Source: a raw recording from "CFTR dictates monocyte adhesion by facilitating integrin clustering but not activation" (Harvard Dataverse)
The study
The authors ask how CFTR, the channel mutated in cystic fibrosis, affects monocyte adhesion and integrins. The flow-chamber recordings cover three experiment days, with or without the chemokine CCL2 and with 0, 10 or 50 µM CFTR inhibitor.

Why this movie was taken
It is one of several fields from 8 September 2022 with CCL2 and no inhibitor, for comparison with the other conditions. 'Rolling field 4' names the assay, not what each cell does. The authors' sheets label the run '5P10I10CCL2'; the paper describes a chamber coated with P-selectin and ICAM-1. The monocytes' source is not recorded for this assay (human blood monocytes are used elsewhere in the study). One greyscale transmitted-light view with DIC-like relief; nothing is labelled, so integrins cannot be seen. Dark bands at top or bottom appear to be channel walls. Flow runs right to left (inferred). 512 x 512 px, about 0.97 µm per pixel (inferred). 200 frames, 0.3 s apart, 0 to 59.7 s; every third raw frame is shown, without registration or shading correction. Shear stress and time since flow began are unknown; no addition during the movie is recorded.

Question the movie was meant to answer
How do monocytes behave on the coated surface under flow with CCL2 and no CFTR inhibitor: which move, how fast, and which stay in place?

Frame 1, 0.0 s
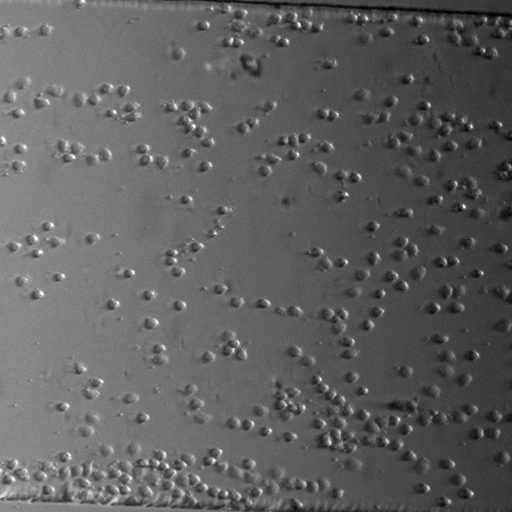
Monocytes are being tested on a surface that imitates inflamed vessel wall. In leukocytes generally, PSGL-1 on the microvilli binds P-selectin through bonds that form and break quickly, so flow rolls the cell along slowly instead of sweeping it away. CCL2, acting through CCR2, can then switch β2 integrins such as LFA-1 and Mac-1 to states that grip ICAM-1, turning rolling into arrest. CFTR is uninhibited here, so this field gives the reference balance between moving and held cells.

The chamber already holds a few hundred cells, so monocytes have been accumulating before recording began. Most are compact and round, roughly 12 µm across, with little sign of spreading; a minority have ragged or elongated outlines, which may be early protrusions, attached fragments or damage. Cells are denser toward the upstream side and along one wall, where slower flow probably favours settling and capture. Many sit in short chains and clusters, perhaps because bound cells catch or shelter later arrivals, though patchy coating could do the same. Softer-looking cells probably lie above the focal plane and may not be bound. One frame cannot separate rolling from arrest; displacement downstream will.

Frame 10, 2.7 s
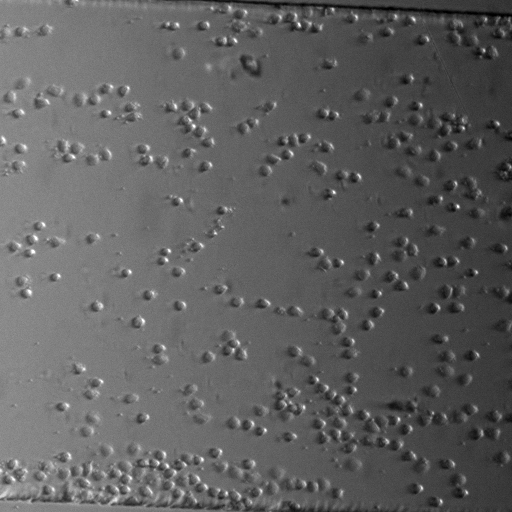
The monocytes split into two behaviours: a minority roll while most hold still under the same flow. Compact cells in the downstream half creep with the flow, the fastest covering about 13–15 µm in 2.7 s (roughly 5 µm/s), others 1–4 µm/s. These cells pass through intermediate positions, at speeds that fit selectin-type rolling, in which P-selectin bonds probably form at the front as rear ones break. By this measure about one tracked cell in ten moves at 1 µm/s or more.

Near the upper wall, a touching pair breaks away together. It creeps until 1.8 s, is carried about 100 µm by 2.4 s, mostly within a single 0.3 s step, and then creeps again just past a held cell. Its last bonds probably failed, flow swept it along, and new P-selectin bonds caught it again, perhaps helped by a brush with that cell.

Most cells, including much of the mid-field chain and the upper clusters, keep their places. Rolling and stationary cells lie close together, so local flow alone is unlikely to explain the split; CCL2-driven β2-integrin grip on ICAM-1 is a plausible cause, but patchy coating is another. The softer-looking cells also stay put, so they are probably flattened or attached at another height.

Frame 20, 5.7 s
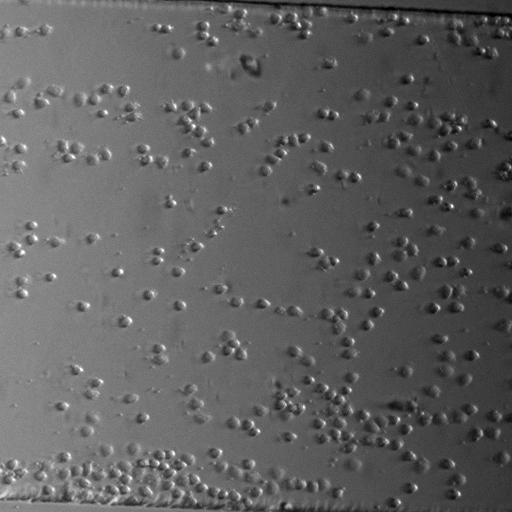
The rollers keep moving at nearly constant pace, which fits P-selectin bonds forming and breaking in balance, with no firm integrin grip yet. Two isolated monocytes in the downstream half advance about 13 µm in 3 s (4–5 µm/s) without a clear pause. Neighbours creep at 2–3 µm/s, and a cell near the lower wall apparently covers about 40 µm, probably in part carried by flow between bonds. This spread probably reflects different bond numbers or local shear.

Rollers are now meeting stationary cells. Near the upper wall, two touching rollers swap order: the rear one climbs alongside its partner, then skips about 20 µm past it between 5.4 and 5.7 s to lie beside a held monocyte, while the front one advances only about 8 µm. Contact probably lifted the rear cell off its bonds, and the held cell stopped it for the moment. Another roller closes onto the mid-field chain. Bound cells may thus help build clusters by obstructing or catching rollers, although whether these newcomers stay is still open.

Several compact, isolated monocytes also hold fast close to rollers, so crowding is not required for arrest. Integrin–ICAM-1 adhesion could explain their hold, but cannot be seen here.

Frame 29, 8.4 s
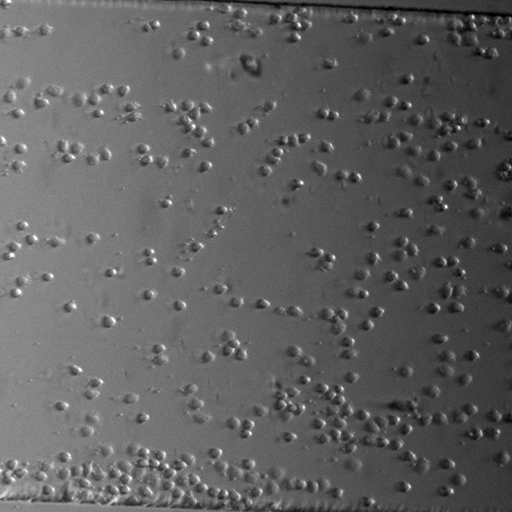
The monocytes keep their two behaviours, and contact with a held cell does not by itself stop a roller. The pair that came up beside a held monocyte near the upper wall has moved on 5–8 µm. Another roller slips about 8 µm past a stationary neighbour, and one is deflected around a held cell near the middle of the field. Held cells therefore obstruct and redirect, which weakens the idea that they readily capture newcomers, although the roller touching the mid-field chain now advances only about 3 µm.

Free rollers still cover 12–16 µm in 2.7 s (4.5–6 µm/s), close to their earlier pace, so selectin bonds probably still turn over without integrin locking. A surface bump on one seems to shift around the cell, hinting at true rotation. Two touching monocytes turn about each other as they travel, so they may be stuck together.

Most cells hold position, and I see no clear new arrest or release.

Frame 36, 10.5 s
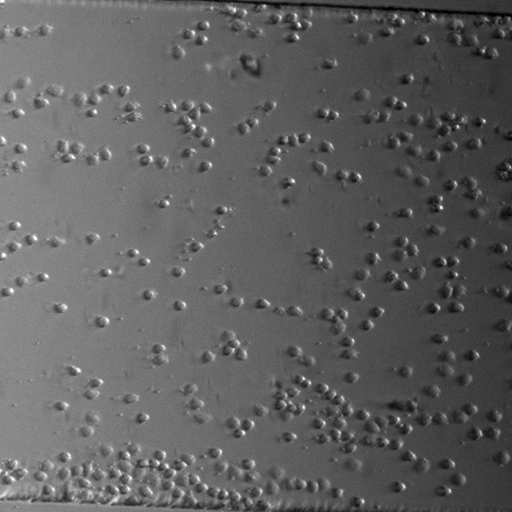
The rolling monocytes now move less evenly, as expected when a few short-lived bonds, rather than a firm grip, hold them. Along the crowded lower wall, one monocyte advances only about 2 µm in 1.2 s beside a flattened held cell, then passes it and covers roughly 15 µm in 0.9 s. It was probably held back briefly by contact or extra selectin bonds, then slipped free. Two touching rollers in the downstream half part as one advances about 15 µm and the other 5–6 µm. If this is the pair seen turning about each other, their attachment was weak or only contact.

Elsewhere, rollers slide 10–12 µm into gaps between held cells, but only later frames can show whether they lodge there. Near the upper wall, a pair has gone from view with no obvious match downstream, so it probably detached or was barely tethered.

Most monocytes still hold position, and no roller shows convincing integrin-type arrest.

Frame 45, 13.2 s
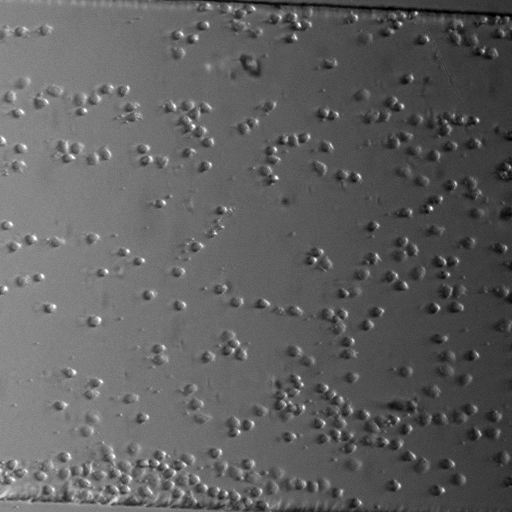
The mobile monocytes now show a range of speeds, so the earlier division into rollers and held cells was too simple. Isolated downstream cells under similar flow cover about 10, 7 and 4 µm in 2.7 s (roughly 4, 2.5 and 1.5 µm/s), moving in small, fairly steady steps. More selectin bonds could slow some of them. In neutrophils, partly activated LFA-1 also slows rolling on ICAM-1 before arrest, and CCL2 might do something similar here, though these frames cannot tell the two apart.

Contacts remain weak. One monocyte moves about 13 µm off a flattened held cell that it had overlapped, another slips about 9 µm away from its stationary partner, and two near the upper wall advance 9–10 µm while their neighbour stays put.

A fast roller (about 5.5 µm/s) has just reached the tail of a held chain, and another appears to slow against flattened cells at the lower crowd. Both are candidates for capture, but neither has yet stayed long enough to count as arrested.

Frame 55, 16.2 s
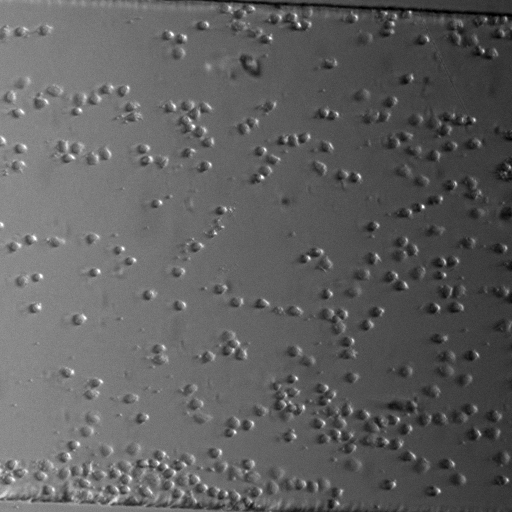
The monocytes show that even an apparently firm hold can fail. An isolated compact cell downstream, which had shifted less than 5 µm since the start, is in place at 14.4 s and gone at 14.7 s, with no match further on. Its last bonds probably broke together, so some of the cells counted as held were not locked by stable integrin grip.

One capture candidate also comes free. At the lower crowd, the cell that had slowed against a flattened neighbour slips off and travels about 30 µm, most of it in the first 1.5 s, then slows to about 5 µm/s. New P-selectin bonds probably caught it again, since a freed cell would be swept on.

Other contacts are equally temporary. Two cells leave the curved mid-field chain by roughly 10 and 14 µm while their neighbours hold, and another moves about 15 µm off a flattened cell. In contrast, an upstream roller that came up against the tail of a cluster has slowed almost to a standstill since about 15 s; obstruction or integrin grip could explain it.

Two isolated downstream rollers still advance about 14 µm (4.6–4.8 µm/s), while others creep at 1–3 µm/s. Most cells remain in place.

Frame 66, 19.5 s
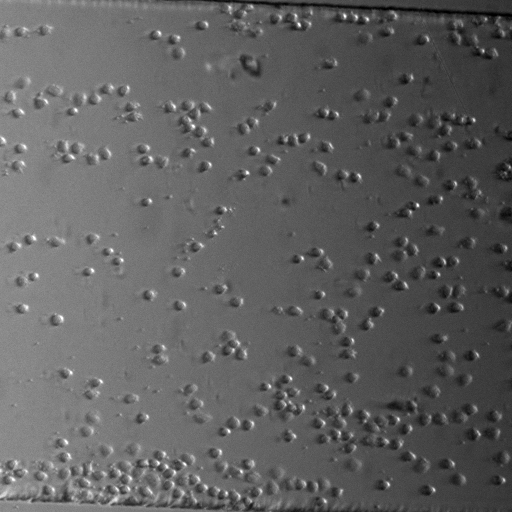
The monocytes lose hold more readily than they strengthen it, and a cell that had been held since the start now goes. In a mid-field row, one monocyte shifts less than 2 µm until 17.4 s, slips about 4 µm by 18.0 s, then lurches about 10 µm in 0.3 s to press against the held cell ahead. It rolls past that cell's flank and is gone by 19.5 s, with no obvious match downstream. Its slow slippage and sudden loss fit a dwindling set of bonds better than a stable integrin grip.

The fastest isolated downstream roller covers about 20 µm (6.5 µm/s), including a short skip at roughly twice its usual pace. With no neighbour beside it, the skip probably reflects a momentary shortage of selectin bonds.

Other rollers span 2–4 µm/s. Near the upper wall, two neighbours separate, advancing about 12 and 7 µm while the flattened cell beside them holds. Two upstream rollers are candidates for capture: one has been still behind a cluster since about 15 s, and another, rolling close along the upper wall, has just slowed into a place that a held cell left a few seconds earlier. Most monocytes stay in place.

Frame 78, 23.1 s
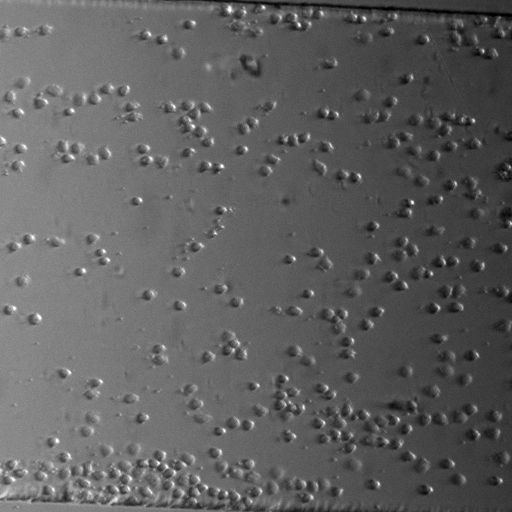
The monocytes show loss and holding side by side. Near the upper wall, a cell that had held since the start, moving about 5 µm in all, jumps about 10 µm downstream in the last 0.3 s of this interval and keeps contact with the surface. Its last strong bonds probably broke while P-selectin bonds kept it tethered, turning a held cell into a roller. At the downstream edge, a small cell creeps about 5 µm along a stationary neighbour until 22.2 s and is gone at 22.5 s while the neighbour stays, far too fast for rolling, so flow probably carried it off.

Two upstream rollers have stopped. One has been nearly motionless behind a cluster for about 8 s, the other beside a held cell at the upper wall for about 3.5 s. Obstruction and integrin grip both fit, and a longer stay is needed to tell.

In mid-field, a roller covers about 25 µm, at first near 9 µm/s and then 5–6 µm/s, and now meets a held cell. The slowing begins before contact, so added bonds or local shelter from flow may contribute.

The fastest isolated downstream roller keeps near 6 µm/s, while others span 2–4 µm/s. Most other monocytes have not moved measurably.

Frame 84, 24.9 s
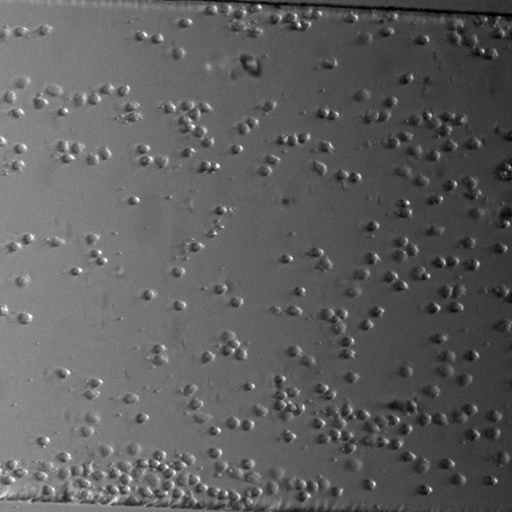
The rolling monocytes keep a steady grip that slips slowly, and the longest stop behind held neighbours now ends. The upstream roller that had been nearly motionless at the tail of a cluster for about 8 s comes loose at 23.4 s, works its way through the cluster and has travelled about 40 µm by 24.9 s. Contact therefore held it without locking it, and if integrins took part, their grip was reversible.

The cell released near the upper wall at 23.1 s rolls on another 4 µm. It keeps contact after failing to hold, as expected if P-selectin bonds replace a lost firmer attachment.

The fastest isolated downstream cell advances about 9 µm in 1.8 s (5 µm/s) in small, regular steps, slightly slower than its earlier 6 µm/s. Other rollers cover 3–8 µm, and a pair near the upper wall moves about 5 µm while keeping its spacing, so its two cells probably meet similar shear and bond numbers.

The roller that stopped at the upper wall still has not moved, more than 5 s on. Most other compact monocytes show no measurable movement beside cells rolling at 4–5 µm/s, as expected of integrin–ICAM-1 adhesion, but locally dense P-selectin could also contribute.

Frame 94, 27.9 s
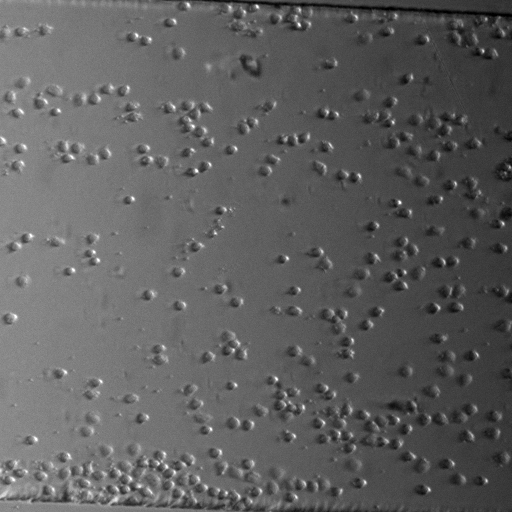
The monocytes continue to roll through brief bonds, and neighbours still redirect or delay them more often than they hold them. A compact roller behind a held cell in mid-field apparently skirts it, shifting about 5 µm sideways and 20 µm downstream while the held cell stays put. The roller that came free of the upstream cluster slides almost 40 µm over flattened cells and now touches a held pair. One contact fails and another forms, and only a longer stay would suggest integrin capture.

Isolated rollers still cover 13–18 µm in 3 s (4–6 µm/s). The leading one, now near the downstream edge, keeps about 5 µm/s, so bond formation and loss probably remain balanced. Others advance only 4–8 µm, including two touching cells that move about 6 µm together.

On the upstream side, a newcomer that had rolled up to a held pair is last seen overlapping it at 27.3 s and is gone at 27.6 s, while the pair stays. It probably detached, as no clear match lies downstream. Close by, a monocyte held since the start begins to slip, about 6 µm by 27.9 s. The roller stopped at the upper wall has now been still for 8 s; most other cells hold.

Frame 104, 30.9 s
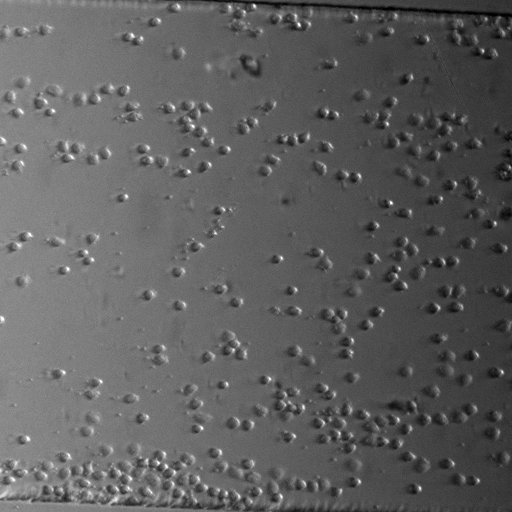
The monocytes continue to roll with regular slippage, so P-selectin bonds probably still form about as fast as they break. The leading isolated roller partly crosses the downstream edge at roughly 4 µm/s, without ever having arrested while in view. Near the upper wall, the cell that had held until 23 s now rolls about 15 µm (5 µm/s), but most rollers advance only 5–9 µm (2–3 µm/s).

Another long hold fails completely. The upstream monocyte that had just begun to slip, after holding for about 26 s, jumps about 16 µm by 28.5 s and is gone at 28.8 s, so its last bonds probably broke in quick succession.

Two touching cells in the downstream half again move 6–8 µm together. Such shared pace may reflect similar shear and bonding as much as adhesion between them. Elsewhere a roller pulls about 10 µm clear of its stationary partner, and another slips 8 µm off a flattened cell. The newcomer at the held pair shifts sideways and about 5 µm across its neighbours, so contact has slowed it without locking it.

Isolated monocytes beside the rollers still hold, consistent with integrin-supported arrest established before recording, though the losses show that not every early hold is firm.

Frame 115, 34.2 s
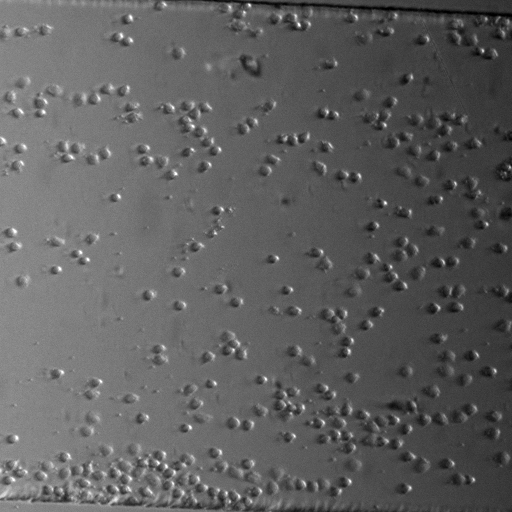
The rolling monocytes still differ in how strongly they hold, and local flow alone seems unlikely to set their speeds. Near the upper wall, a lone roller covers about 26 µm (8 µm/s) and draws level with a pair that advances only 10 µm (3 µm/s). The faster cell lies nearer the wall, where flow should be weaker, so it probably carries fewer P-selectin bonds or crosses sparser coating.

Near the downstream edge, a monocyte that had held for over 20 s and then crept jumps about 10 µm at 32.1 s and stays almost still for about 2 s beside a held cell. Its original hold has failed, and this new stop could be integrin grip or simple obstruction.

The small newcomer stays pressed against the held pair on the upstream side, sliding only about 2 µm, so the contact still delays it. The leading roller has left the field without arresting. The roller that stopped at the upper wall has now been motionless for almost 15 s and is the clearest candidate for arrest, although it lies against held cells and the wall, where flow is weak. Most other rollers span 1–4 µm/s, and most monocytes hold.

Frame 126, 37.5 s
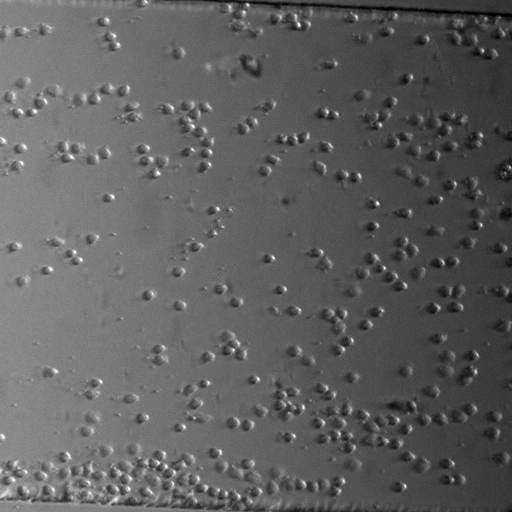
The rolling monocytes again slip free of contacts that looked like capture. Near the downstream edge, the cell that had stopped beside a held neighbour at 32 s stays for about 4 s, creeping some 4 µm, then rolls out of the field by 36.6 s, so that stop was a delay, not lasting integrin-supported arrest. An isolated monocyte downstream that has only crept since the start slips about 5 µm from 36.9 s. At the upstream end of the curved mid-field chain, a cell that held until about 28 s is also slipping, about 4 µm in this interval. Slow slippage seems to precede release in these cells.

Contact does slow rollers. In the downstream half, a monocyte moving near 7 µm/s falls to about 3 µm/s as it comes alongside a flattened held cell. Friction, shelter from flow or added bonds could explain this, but it has not stopped.

Near the upper wall, the lone roller averages about 7 µm/s. It skips about 14 µm around 37.2 s, when its outline fades as if it lifts off, and is then caught again. The slower pair swings round, the rear cell advancing about 12 µm and the front one 6–7 µm. The roller stopped at the upper wall for 18 s still holds, as do most other monocytes.

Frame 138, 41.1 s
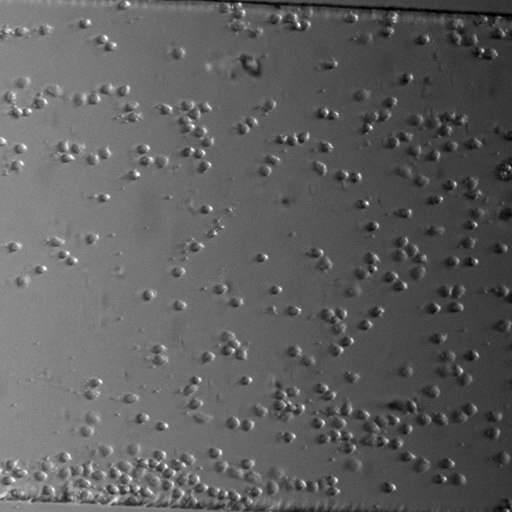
The rolling monocytes show both bond failure and apparent recapture. Near the upstream edge, a newly arrived monocyte skips about 30 µm between 40.2 and 40.5 s, then slows to roughly 4 µm/s short of a held pair. If it is one cell, it was probably carried by flow after losing its tethers, until new P-selectin bonds caught it. By 40.8 s the front cell of that pair, held for 40 s until now, has come loose, and it lies about 18 µm downstream beside a stationary trio at 41.1 s. The newcomer had not reached it, so the timing may be chance; its hold, however long, was reversible.

The isolated downstream monocyte that had crept since the start, about 28 µm in all, is gone after 37.5 s without a clear match, so it probably detached. The cell slipping from the curved mid-field chain now rolls 7 µm (2 µm/s). Another rolls about 17–20 µm off a held cluster.

The lone roller near the upper wall slows to about 5 µm/s. Most free rollers creep 5–10 µm (1.5–3 µm/s). The roller stopped at the upper wall stays put as another cell comes up against it from 39.3 s. Most other monocytes hold.

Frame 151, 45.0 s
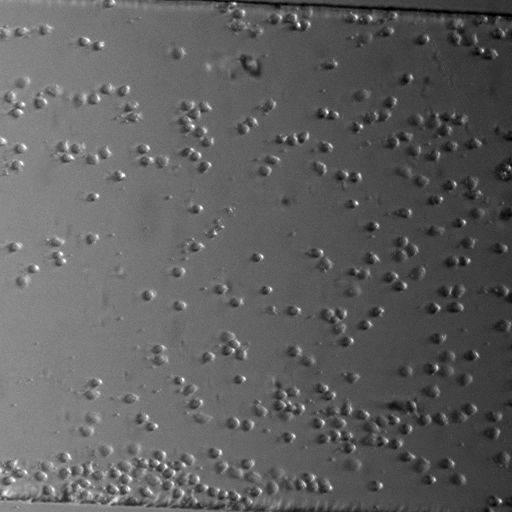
The monocytes' holds keep failing, now including two that lasted from the start of recording. One beside a held partner, which had crept and then slid about 14 µm, shows as a fainter outline about 11 µm downstream at 41.7 s, then vanishes. Near the upper clusters another, which crept about 6 µm in 42 s, fades in the same way at 42.9 s and is gone by 43.5 s. Both were probably lifting off as their last bonds broke. The cell loosened at 40.8 s stays beside the held trio until 42.3 s and is gone at 42.6 s, so its recapture was brief. The roller behind it creeps about 7 µm to meet the remaining held cell, another unproven capture.

One small monocyte is almost still against a flattened cell for over 3 s, then jumps about 15 µm past it within 0.6 s. A pause of several seconds is therefore not proof of integrin-supported arrest. At the upper wall, by contrast, a cell still holds where a roller stopped at 19.5 s, after another has rolled past it.

The lone roller near the upper wall is also lost without a clear match. The pair it overtook turns as its cells advance about 18 and 12 µm. Isolated rollers mostly cover 4–13 µm (1–3.5 µm/s), while most other monocytes hold.

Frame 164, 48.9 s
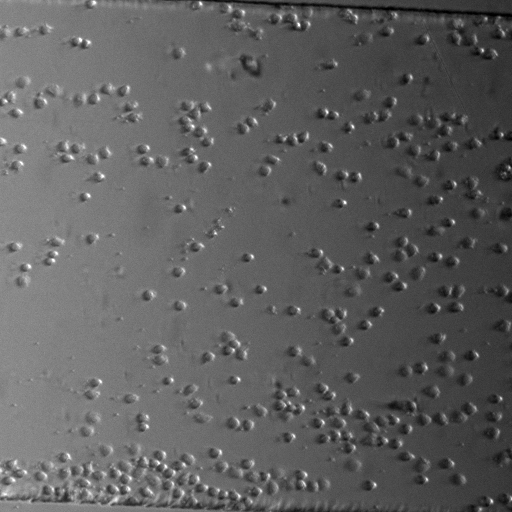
The rolling monocytes are in a steadier phase: in the open downstream region, P-selectin bonds probably form about as fast as they fail. Two isolated cells there cover about 19 and 16 µm in 3.9 s (4–5 µm/s) in small steps without a clear skip, while neighbours nearby advance 6–9 µm. This persistent difference suggests that bond number varies from cell to cell, though coating could vary too.

Touching rollers can shift against each other. Near the upper wall, the rear cell of the turning pair advances about 13 µm and the front one 8 µm, so the gap closes. In another downstream pair, the trailing cell moves ahead of its partner, so any adhesion between them allows turning.

Held cells remain poor traps: one roller passes about 17 µm between stationary neighbours, and another moves 8 µm to lie alongside a held cell, its capture unproven. A monocyte newly visible at the upstream edge probably rolled in. Most others hold, without clear new arrest.

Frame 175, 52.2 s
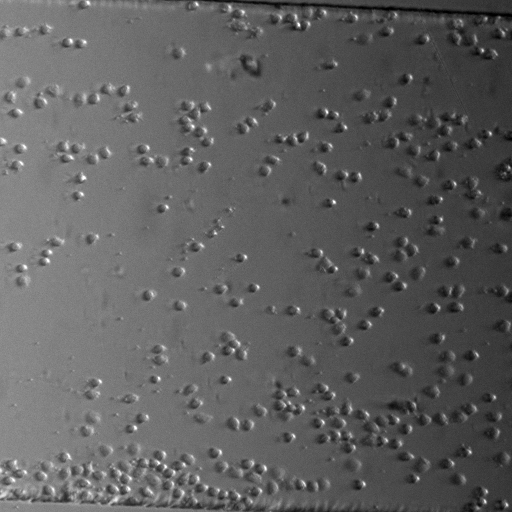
The rolling monocytes again show tether loss followed by apparent recapture. On the upstream side, an isolated cell creeps about 6 µm until 51.0 s, then apparently travels about 60 µm by 51.6 s and slows to roughly 7 µm/s beside a held cell. If it is one cell, its last bonds failed and flow carried it until new P-selectin bonds, perhaps helped by the neighbour, caught it.

Another monocyte, pressed against a flattened cell, advances only 5–6 µm in 2.7 s, then jumps about 14 µm across it in 0.6 s. This strengthens the view that obstruction can imitate arrest. A third moves about 11 µm off its stationary partner.

Isolated downstream rollers cover 17, 13 and 6 µm (5, 4 and 2 µm/s), probably reflecting different bond numbers. In the turning pair, the front cell now outpaces the rear, 8 against 5 µm, so their attachment is loose or absent. Most monocytes hold, without clear new arrest.

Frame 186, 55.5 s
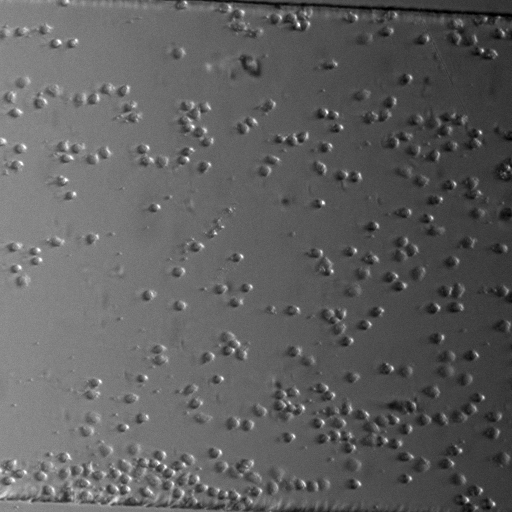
The rolling monocytes keep a steady grip: P-selectin bonds probably re-form fast enough to prevent the sudden tether losses seen in the last interval. Most open-field rollers cover only 5–13 µm in 3.3 s (1.5–4 µm/s). One with a ragged outline advances about 18 µm (5.5 µm/s) and overtakes a rounder neighbour that moves 7 µm. With nearly the same shear on both, cell-to-cell differences in bonding are a likely cause, although contact area could matter, and a ragged outline here does not mean firm attachment.

On the upstream side, a monocyte that overlapped a held cell, possibly the one apparently recaptured at 51.6 s, rolls about 11 µm clear and is still tethered. Another slides 9 µm off a flattened partner. In contrast, one roller advances about 10 µm to touch a held cell, and another near the lower crowd probably climbs onto its neighbour; both captures are unproven. Most monocytes hold, with no clear conversion to arrest.

